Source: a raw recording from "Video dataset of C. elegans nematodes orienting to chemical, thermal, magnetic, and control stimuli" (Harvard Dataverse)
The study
The authors film groups of wild-type C. elegans on agar in chemical, thermal or magnetic gradients and in matching controls, to compare behavioural strategies. Each assay gives one movie, used for tracking animal centroids.

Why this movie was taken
It is one repeat of the linear thermal gradient assay, the raw version without track overlay. Nominally 20-30 day-1 adult N2 worms, raised at 25 C, were placed together in a droplet at the centre of a 10 cm agar square, at about 23 C in a 0.5 C/cm gradient (20 to 25 C edge to edge) present throughout. The gradient direction in the image is unknown. Worms can crawl away only once the droplet is absorbed; that time is not recorded. Single greyscale view, no fluorescent marker: worms are small bright curves and merge when clumped. Only the central ~36 mm is seen (roughly 56 µm/pixel, inferred), so worms may leave or re-enter. 360 frames, 5 s apart, about 30 min (inferred; no timestamps). Undulations are not resolved. Background subtraction dims static objects, including worms that stay put, and leaves dark halos around clumps. Fixed marks are taken to be plate features, reflections or pen marks.

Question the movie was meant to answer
How do the worms move and distribute over time from the release point in a thermal gradient?

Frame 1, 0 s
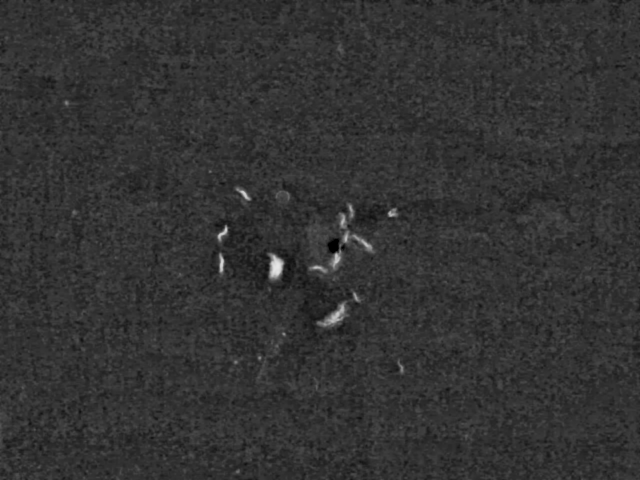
The system is a group of freely crawling adult *C. elegans*, each about 1 mm long, which travel by passing dorsoventral body waves against the agar and steer by mixing forward runs with reversals and sharp turns. Work elsewhere shows that the paired AFD neurons sense temperature through cGMP signalling (guanylyl cyclases GCY-8, GCY-18 and GCY-23 and TAX-2/TAX-4 channels), store a memory of cultivation temperature (PMC9725164), and drive interneurons such as AIY that adjust turning and run length. These worms were raised at 25 C and start near 23 C, so a drive toward the remembered temperature would favour the warm side. That drive may be weak: in one laboratory's assays, worms below their cultivation temperature biased their movement neither up nor down the gradient (PMC1450292). A worm crawling at a typical 0.1-0.2 mm/s straight along the gradient would feel only about 0.005-0.01 C per second, so any bias must emerge from many small decisions over minutes.

The population is still near its release point, within about 10 mm, but not as one mass. Two dense clumps, probably several touching worms each, lie among a loose central group and scattered single animals, most of them extended or gently bent. A small folded-looking mark beside the group is a plate feature, not a worm. The separated worms suggest that some are already free of the droplet, though one frame cannot show movement. No directional bias can be judged yet.

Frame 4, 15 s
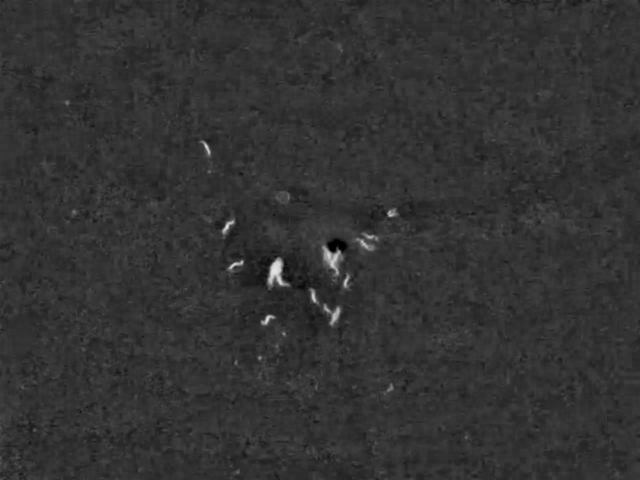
The worms are already crawling freely and dispersing, so at least part of the group is clear of the droplet. The outermost animal makes a steady forward run of about 3.4 mm (roughly 0.2 mm/s), enough to change its temperature by at most about 0.17 C if it ran along the gradient. The lower clump first strings out, then breaks into separate worms, and one leaves at a similar speed. The other clump stays put but forks at its lower edge, probably as individuals begin to work free. Several worms remain bunched at the centre.

Reorientation accompanies the runs. One worm beside the persistent clump bends into a hook, then straightens and moves toward the clump, consistent with a sharp turn, possibly after a reversal too brief to resolve.

Headings differ between animals, which suggests local search rather than visible thermotaxis so far.

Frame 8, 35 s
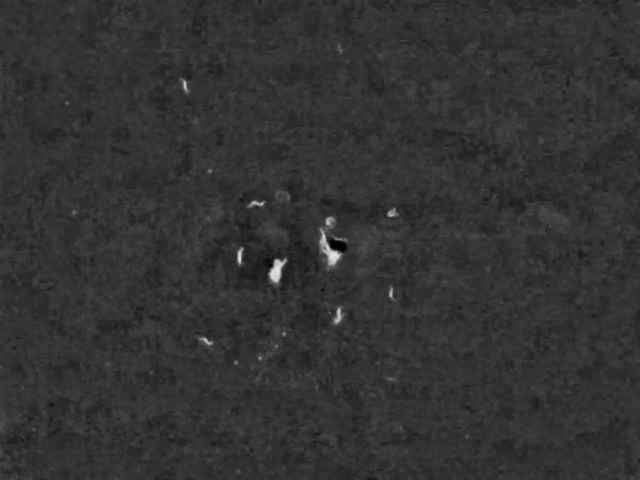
The population now splits between worms leaving and worms gathering. Three singles keep crawling outward at about 0.15-0.2 mm/s on different headings, including the outermost animal, which adds about 3.7 mm. Meanwhile at least two worms from the gap between the clumps crawl into the upper clump within 10-15 s and merge with it. One seems to be the lower prong of the other clump, which detaches first, supporting the earlier guess that animals were working free. N2's NPR-1 variant makes worms solitary in standard assays on food, so this regrouping may be chance contact or residual droplet moisture holding bodies together by capillarity. Chemical attraction is also possible, because indole ascarosides make even solitary N2 hermaphrodites aggregate at low density in other work (PMC3254649).

A worm left of the clumps shows a clear reorientation: it shortens, folds into a U, then straightens on a new axis within about 15 s, consistent with an omega turn. In other work, RIV and SMD motor neurons help shape this deep bend. Another worm coils at the upper clump's edge.

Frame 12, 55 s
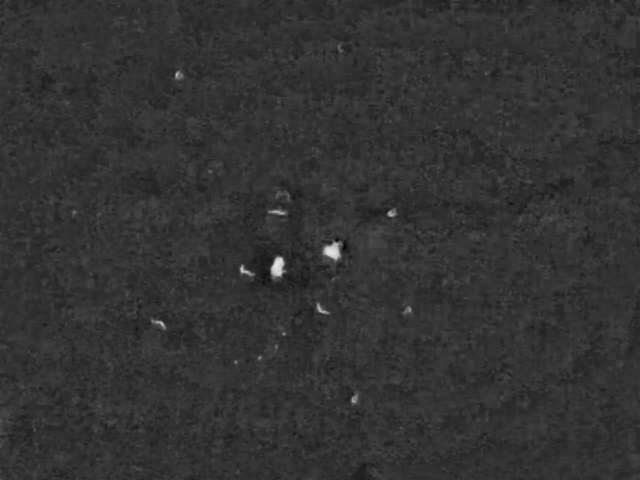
Reorientation now dominates over outward running: several scattered worms end their runs and turn. The outermost animal stops gaining distance by about 40 s, hooks, backtracks slightly and ends tightly folded, consistent with a reversal and omega turn. One far below the clumps crawls about 2 mm in 10 s, veers onto a new axis and ends folded, and the rightmost single also shortens after a brief advance. Only the lower-left worm sustains its run, at about 0.14 mm/s.

Frequent turning is typical of local search soon after worms leave food, when AIB and other interneurons favour reversals. AFD could bias turn timing, but so few turns cannot reveal thermotaxis.

Below the upper clump, two touching worms separate; one probably joins the clump, although 5 s sampling leaves its path uncertain. The coil at that clump's edge opens, then merges as the clump compacts, so animals are still gathering there.

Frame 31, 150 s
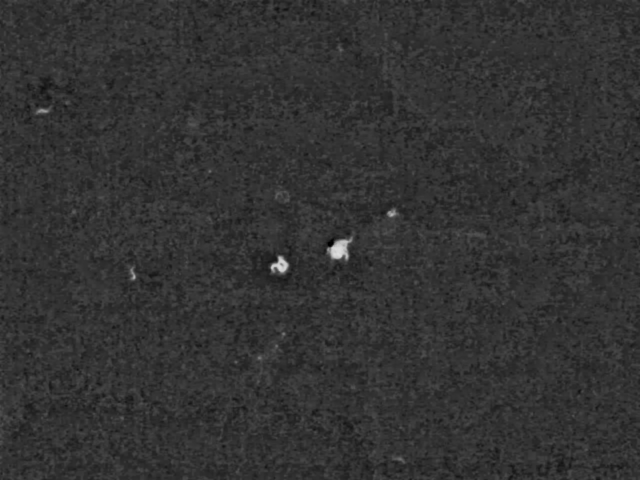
Clumping now outweighs dispersal: the free-moving singles fall from about seven to three as four animals crawl into the two clumps. The worm below the upper clump reaches it by about 85 s, those beside the left clump probably join that one, and the rightmost wanders before probably joining the upper clump after 120 s. These approaches span millimetres, so capillarity could hold worms after contact but cannot draw them in; chance encounters or residual food cues are possible. The clumped animals stay active: one partly emerges from the upper clump at 135 s, and the left clump opens into loops suggesting only a few entwined bodies.

The three that stay out travel separately. The outermost worm leaves its fold, runs inward, then veers and covers about 11 mm net in 65 s, a change of at most 0.55 C, before turning back near the view's edge. The worm far below the clumps runs about 4.5 mm farther out at up to 0.2 mm/s, reaches the lower edge of the view by about 100 s, and turns about there. The lower-left worm stops gaining distance after about 85 s and reorients locally. These differing tracks show no shared thermal bias.

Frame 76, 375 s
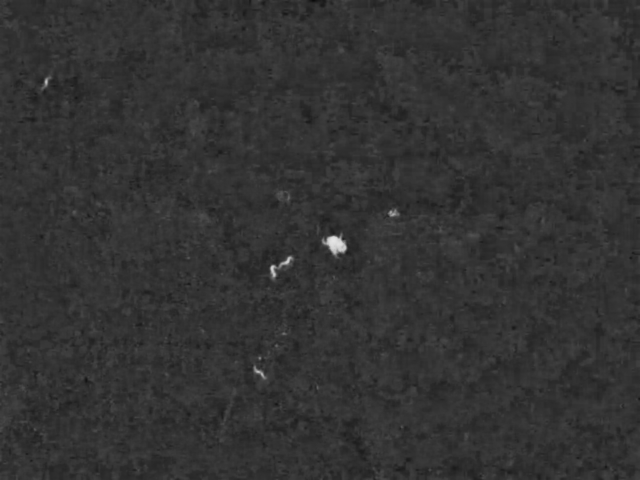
The left clump is losing its worms to the upper one, so the two groups exchange animals while both stay near the release point. It loosens into at least three compact bodies by 190 s, and one worm then crosses the roughly 3 mm gap at about 205 s and probably joins the upper clump. Others leave at about 280 s and 345 s, loop over or straight across, and reach it within 15 s. Two sinuous worms, lying almost end to end, remain. Because contacts break and re-form, capillarity alone does not trap these animals. The repeated one-way transfers suggest that a cue, or simply the larger group, holds worms better at the upper site. There, body ends push out and withdraw, yet the mass does not drift.

The lower-left worm, if this is one animal throughout, leaves its local reorientation with a 6-7 mm run by 190 s (about 0.16 mm/s, at most 0.33 C). It then doubles back, and shorter moves with hooks and folds bring it below the clumps, resembling area-restricted search rather than sustained thermotaxis. The outermost worm alternates rest with short moves: it holds still from about 155 to 210 s, shifts 1-2 mm, then holds still again from about 245 s. The worm at the lower edge passes out of sight by about 165 s; one reappears there at 275-320 s, wanders and is lost again.

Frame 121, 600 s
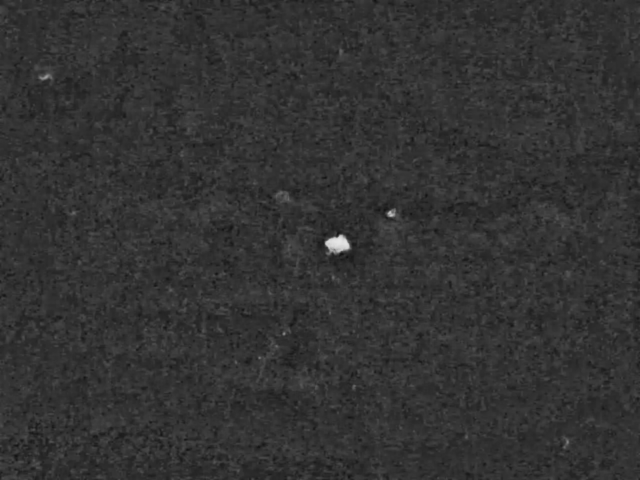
The left group has dissolved into the upper clump, leaving one main aggregate near the release point. By 410 s the left pair re-entwines, while the lower-left worm wanders further out, then heads back inward. At about 430 s a worm slips out of the upper clump's right flank and circles below it, several millimetres out. At 480 s the left pair splits, and one of them crosses straight into the aggregate. At 490 s three singles lie up to about 5-6 mm away; by 560 s none remain outside, and the mass then compacts.

So many arrivals within about 80 s weaken pure chance encounter and suggest attraction, perhaps to residual food or moisture, or to indole ascarosides, which attract N2 hermaphrodites in other assays where simpler ascarosides repel them (PMC3254649). The approaches are not one shared heading: most come from the left or from below, but the last worm passes beneath the aggregate, overshoots by about 2 mm, and turns back into its right flank. Temperature alone would not make worms stop, or turn back, at a stationary clump.

The outermost worm holds one posture until 560 s, then bends and shifts slightly by 600 s, confirming a pause. A probable worm enters at the lower-right edge and moves about 2 mm inward.

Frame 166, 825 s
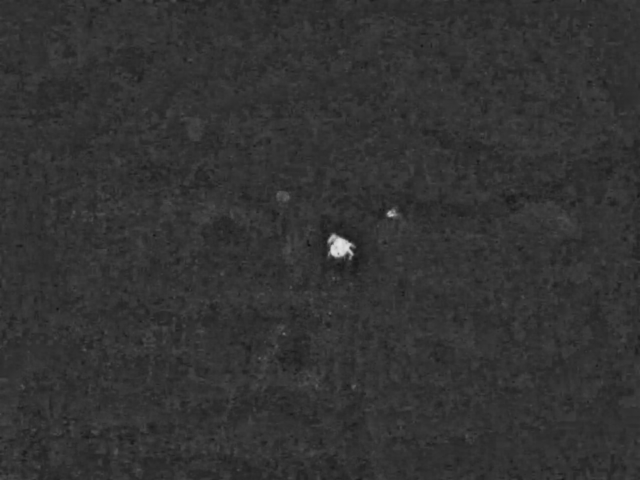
The main aggregate still holds its worms, even though they remain active and can get free. After compacting until about 650 s, it releases two brief excursions. One worm emerges below at 655-665 s, lies wholly detached, and is back in contact by 670 s. Another extends from the opposite side at 670-680 s, detaches, moves within about 2 mm of the clump until 715 s, and touches it again at 720 s. A worm then probes along the upper right flank until about 755 s. Returns from two sides support attraction or retention over physical trapping: worms may reverse when moisture, food residue, pheromone or body contact drops off. AFD can sense small temperature changes, but these excursions span at most about 0.1 C, and the aggregate shows no thermal drift.

The outermost worm ends its long pause with small shifts and bends, then crawls about 2 mm from 730 s to the nearby edge and leaves view by 780 s. The probable entrant crawls about 2 mm farther in by 635 s, then heads back to the right edge and leaves by about 690 s.

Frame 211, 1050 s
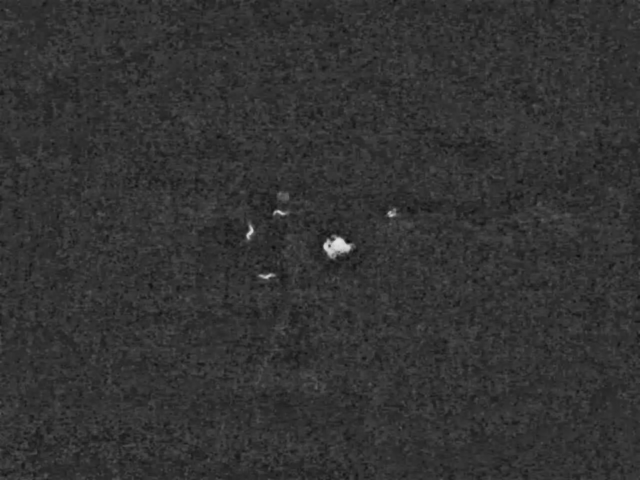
The aggregate is releasing worms again, and by the end three remain free, about 4-5 mm from it, instead of returning at once. The first attempts fail: a worm detaches at 865 s, reaches about 2.4 mm from the clump's centre and is back by about 900 s, and others that push off both flanks at 885-890 s and 990-1010 s also pull back. The worm that leaves at about 955 s stays out. It lies 4.5 mm away by 975 s, turns, then runs to about 6.7 mm at 1020 s (at most about 0.33 C) before doubling back to 4.9 mm by 1050 s. That outward run and return resemble looping local search rather than a sustained thermal run. Two more worms leave at about 1030-1040 s, on the same side as the first.

All three occupy one side of the clump at 1050 s, but so few animals cannot establish AFD-guided bias. Fading moisture or food cues could loosen retention. In other assays, worms also shift from local search to wider dispersal after roughly 15 minutes off food (PMC4358340). The remaining clump stays active.

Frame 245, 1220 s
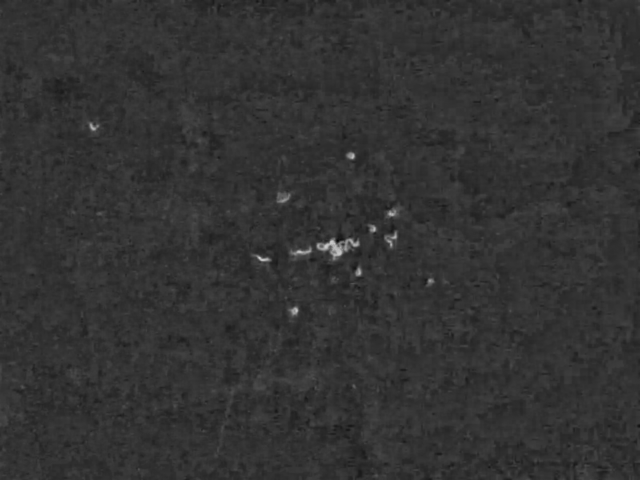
The aggregate is breaking up as outward crawling overtakes whatever held its worms. One worm leaves on the right flank at about 1065 s. The clump turns two-lobed by 1100 s, then opens by 1130 s as bodies string out on one flank and others leave the opposite side. By 1165 s about eight worms surround a looser, branching group that covers more agar than the compact clump did, and by 1220 s it is a row of looping, still entwined bodies. Such a rapid release after long retention suggests that moisture, food residue or another shared cue faded, perhaps helped by the food-deprivation shift noted earlier.

The freed worms spread to all sides. One reaches about 8.5 mm at 1120 s (at most about 0.43 C), then turns back to within 6 mm by 1160 s, and by 1220 s those around the core lie within about 6 mm, so AFD-guided bias is still not evident. At 1220 s most of the separated worms are compact at once, about six of eight against roughly one in six in the surrounding minutes, so they are probably turning. A common disturbance could explain this, but so could coincident reorientations.

Another worm enters far from the clump, runs about 9 mm at roughly 0.15 mm/s, then lingers and bends.

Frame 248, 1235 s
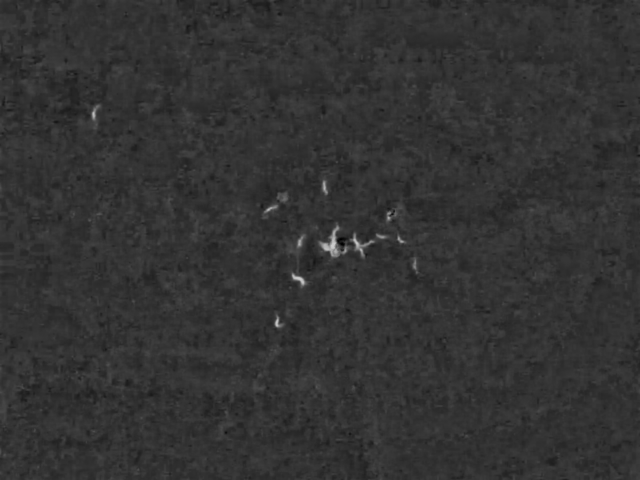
The freed worms finish turning and resume crawling, so the compact shapes at 1220 s were mostly brief reorientations. Most open within 5-10 s, including the distant worm, which straightens onto a new axis. Beside the aggregate, one worm shortens, curls into a C and re-extends nearly perpendicular to its starting line, consistent with an omega turn.

The turns set mixed headings. The uppermost worm runs about 2.3 mm inward (0.15 mm/s), the rightmost also drifts inward, a left-side worm probably crosses a similar distance to below its neighbour, and the lowest moves outward. A worm just below the aggregate vanishes within 5 s, probably rejoining it. Attraction or plain local search could explain the inward moves. Each run spans at most about 0.12 C, and the opposing headings still show no AFD-guided bias.

The remaining aggregate tightens, then by 1235 s opens into a smaller knot and a nearby pair or trio of crossing bodies, so it is still loosening despite the apparent return.

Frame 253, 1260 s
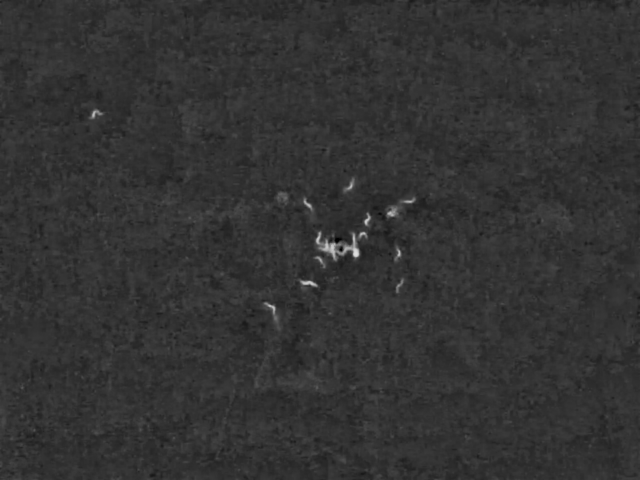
The group stays in local search: worms keep turning near the aggregate rather than dispersing. The knot and its neighbours re-merge by 1245 s, so the loosening was not one-way. The mass then spreads again, and by 1260 s a hooked worm has probably emerged from its upper edge.

The lowest worm makes the clearest reorientation, balling up tightly at 1255 s and re-extending inward within 5 s, consistent with an omega turn. The uppermost worm ends its inward run by 1245 s, shortens and heads back out. One left-side worm creeps to the aggregate's flank. Another first shifts slightly outward, then runs about 2.4 mm (near 0.12 mm/s, at most 0.12 C). The distant worm bends without net travel.

This mix of approach and retreat suggests weakened retention. With headings still opposed, AFD-guided bias is not evident.

At 1260 s a worm lies just beyond the fixed plate mark on the right, having probably been crossing it.

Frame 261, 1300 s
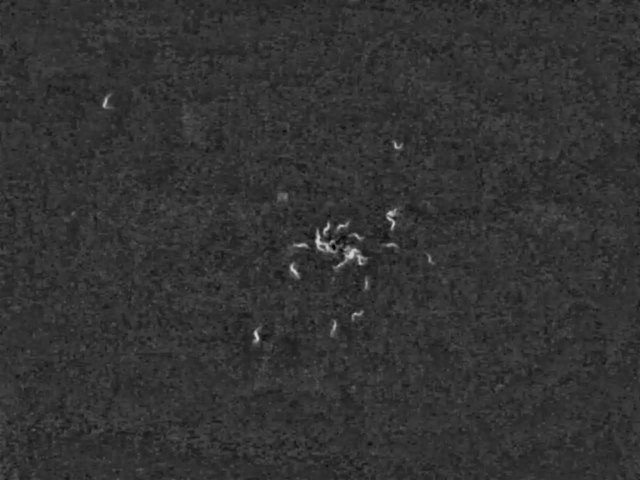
The aggregate is opening from within, strengthening the idea that whatever held it is weakening. Its bodies shift into two subgroups by 1275 s, recompact partly, then by 1300 s fan out around a vacated centre (the dark gap is exaggerated by background subtraction), with several rim worms distinct. The exchange still runs both ways: the upper-left single lingers, then probably crawls into the rim by 1295 s.

Runs now mostly point outward, in different directions. The worm that lay beyond the fixed plate mark lingers, then probably runs about 3 mm in 15 s (0.2 mm/s, at most 0.15 C), while two touching lower-left worms part and one heads further out. The uppermost alternates runs with a pause, then folds. The distant worm advances about 1 mm, backs up, balls at 1285 s and re-extends on a new axis, consistent with a reversal and omega turn.

This radial spread fits dispersal better than AFD-guided bias.

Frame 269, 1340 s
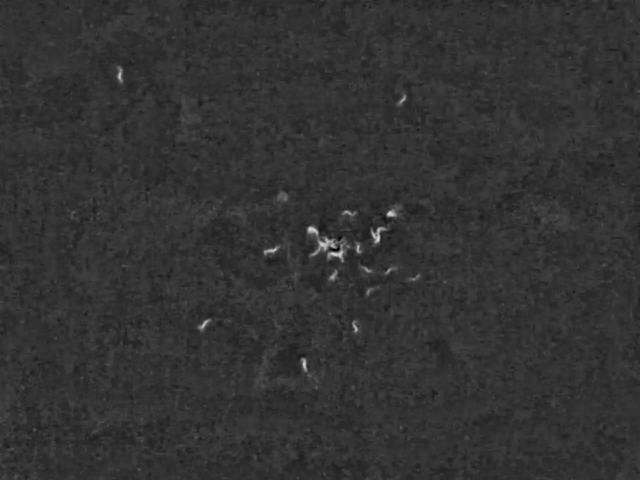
The aggregate keeps shedding worms, so retention is still weakening. The ring breaks into two subgroups by 1315 s and loses more animals after 1325 s, leaving a small, tangled core. One worm has emerged above it, and by 1340 s several singles or touching pairs lie on its right and lower-right flanks. The exchange is not one-way: two left-side worms meet at 1305 s, then one probably rejoins the core by 1320 s while the other edges outward.

Farther out, runs follow reorientations. The uppermost worm lingers, then runs about 2 mm outward in 15 s (0.13 mm/s). The lower-left worm backs slightly, veers onto a new axis and covers about 2.8 mm in 20 s. Two bottom worms nearly touch, then part. The distant worm shortens at 1320 s and re-extends, consistent with a turn.

New releases favour the right, but they are only millimetres away (under about 0.25 C), and the outer headings differ, so AFD-guided bias remains unproven.

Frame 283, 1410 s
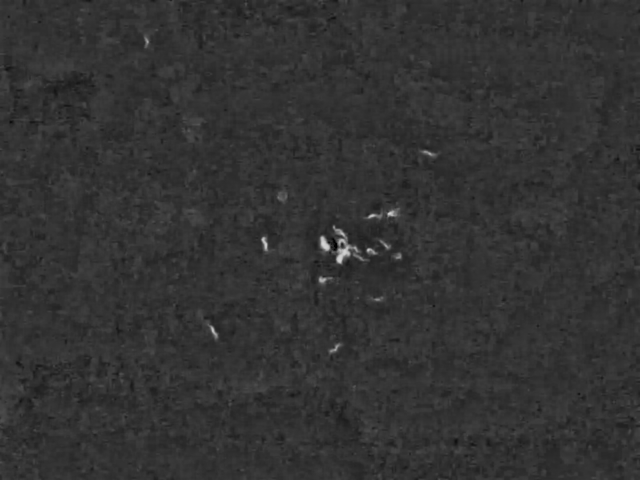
Dispersal stalls: the group keeps exchanging worms locally, so the earlier reading of steadily weakening retention now looks too one-sided. The core tightens by 1365 s, forms a ring by 1400 s and splits into a compact left part and an entwined right part, but it sheds few worms. On its right flank, several singles crawl into loose contact, nearly end to end at 1375 s, then separate. By 1410 s fewer remain, mostly within about 3 mm, so some have probably rejoined. Contact or residual cues could still hold them, as could the frequent turning of local search.

The outer worms gain little ground. The lower-left and bottom animals ball up at 1400 s and re-extend on new axes by 1410 s, consistent with omega turns. The uppermost worm backs up about 1.4 mm, lingers, then runs about 3.5 mm (0.14 mm/s, at most 0.18 C) mainly around the group. Another crosses below the core. A probable worm also lingers at the view's far right edge from about 1345 to 1385 s, so at least one animal ranges well beyond the group. The rightward skew has not grown into a sustained drift, weakening the case for AFD-guided bias.

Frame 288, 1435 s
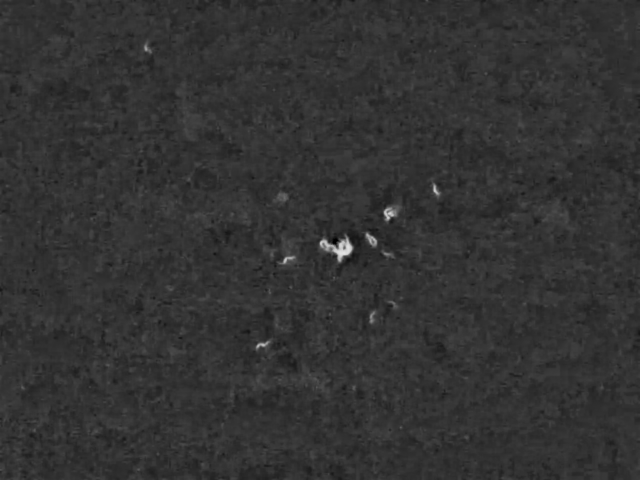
The group is regathering, with worms edging closer to the aggregate from opposite sides. A linear thermal gradient should favour parallel headings, so this convergence fits residual local cues or looping search better than AFD-guided bias, though few animals show it.

The worm just below the core probably joins it by 1415 s, forming a prong that shortens as the core compacts. The upper-right worm swings onto a new axis within 5 s and moves about 2 mm, ending about 1 mm nearer. The left one drifts about 1.5 mm, folds at 1430 s and re-extends toward the core's flank, consistent with a sharp turn. The bottom worm runs about 2.8 mm (0.11 mm/s, at most 0.14 C) on a slanting path that brings it just over 1 mm closer. The lower-left worm curves gradually through about 3 mm and also ends nearer the core, a steered arc rather than a reorientation by one sharp turn.

On the right flank, worms bend and touch, and two probably overlap as a loop, so contact may hold animals locally. Farther right, one worm stops and curls over the fixed plate mark instead of passing it, perhaps exploring its surface by touch. The distant worm bends with little net travel.

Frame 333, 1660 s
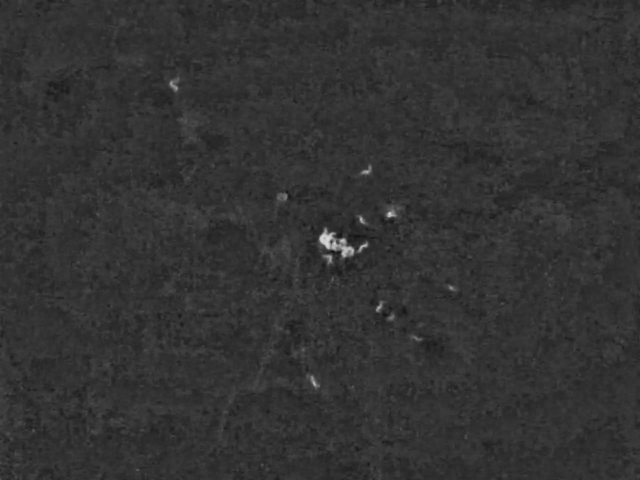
The regathering reverses: the aggregate takes worms back, then sheds them again, so retention here is leaky rather than simply fading. The left worm joins its flank by about 1460 s. The lower-left worm crosses toward the core at about 0.1 mm/s, if identities hold, and hovers only about 1 mm below its edge at 1515-1550 s before touching it. The core then opens into a ring by 1585 s, with several worms strung out below it, becomes a loose tangle by 1620 s and recompacts by 1660 s. The ring suggests worms following the rim or one another, perhaps by touch, rather than a common thermal heading.

More singles now lie beyond the core's lower-right side, up to about 7 mm out (at most 0.35 C), but they come from several directions. The rightmost is the former upper-right worm, which runs about 4.5 mm down past the group at 1495-1525 s and then mostly lingers. Another enters the view from the far right at about 1490 s and runs straight inward for some 12 mm in 60 s (0.2 mm/s, up to about 0.6 C if along the gradient), stopping near the group. Others probably come from the core. These opposed headings argue against one AFD-guided drift, and the entrant shows that worms can return from well outside the view. The distant worm doubles back about 3.8 mm inward, then stalls.

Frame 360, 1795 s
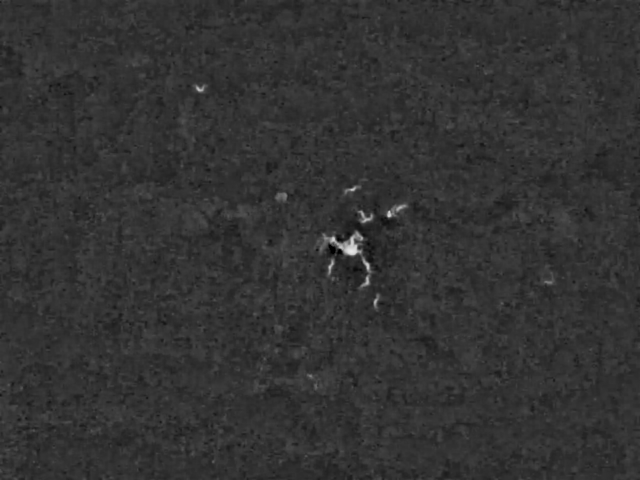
The population ends the half hour still centred near its release point, exchanging worms rather than migrating. The lower-right spread seen at 1660 s mostly reverses: worms there thin out as others reappear nearer the core, and one probably returns about 6 mm at 0.12 mm/s, although sparse views leave identities uncertain. The rightmost animal instead moves about 5.5 mm farther out in separate bouts, reaching about 12 mm from the core (at most 0.6 C). This divergence fits individual switching between local search and dispersal better than shared AFD-guided thermotaxis, but does not exclude a weak bias.

The core keeps rearranging. Two masses at 1680 s give way to looping bodies, a compact right lobe by 1770 s, then strings of bodies at 1795 s, including two worms probably nearly end to end. Touch or residual cues could sustain these contacts. Above the core, one worm balls up at 1770 s, probably turning. The distant worm gains only about 1.5 mm.

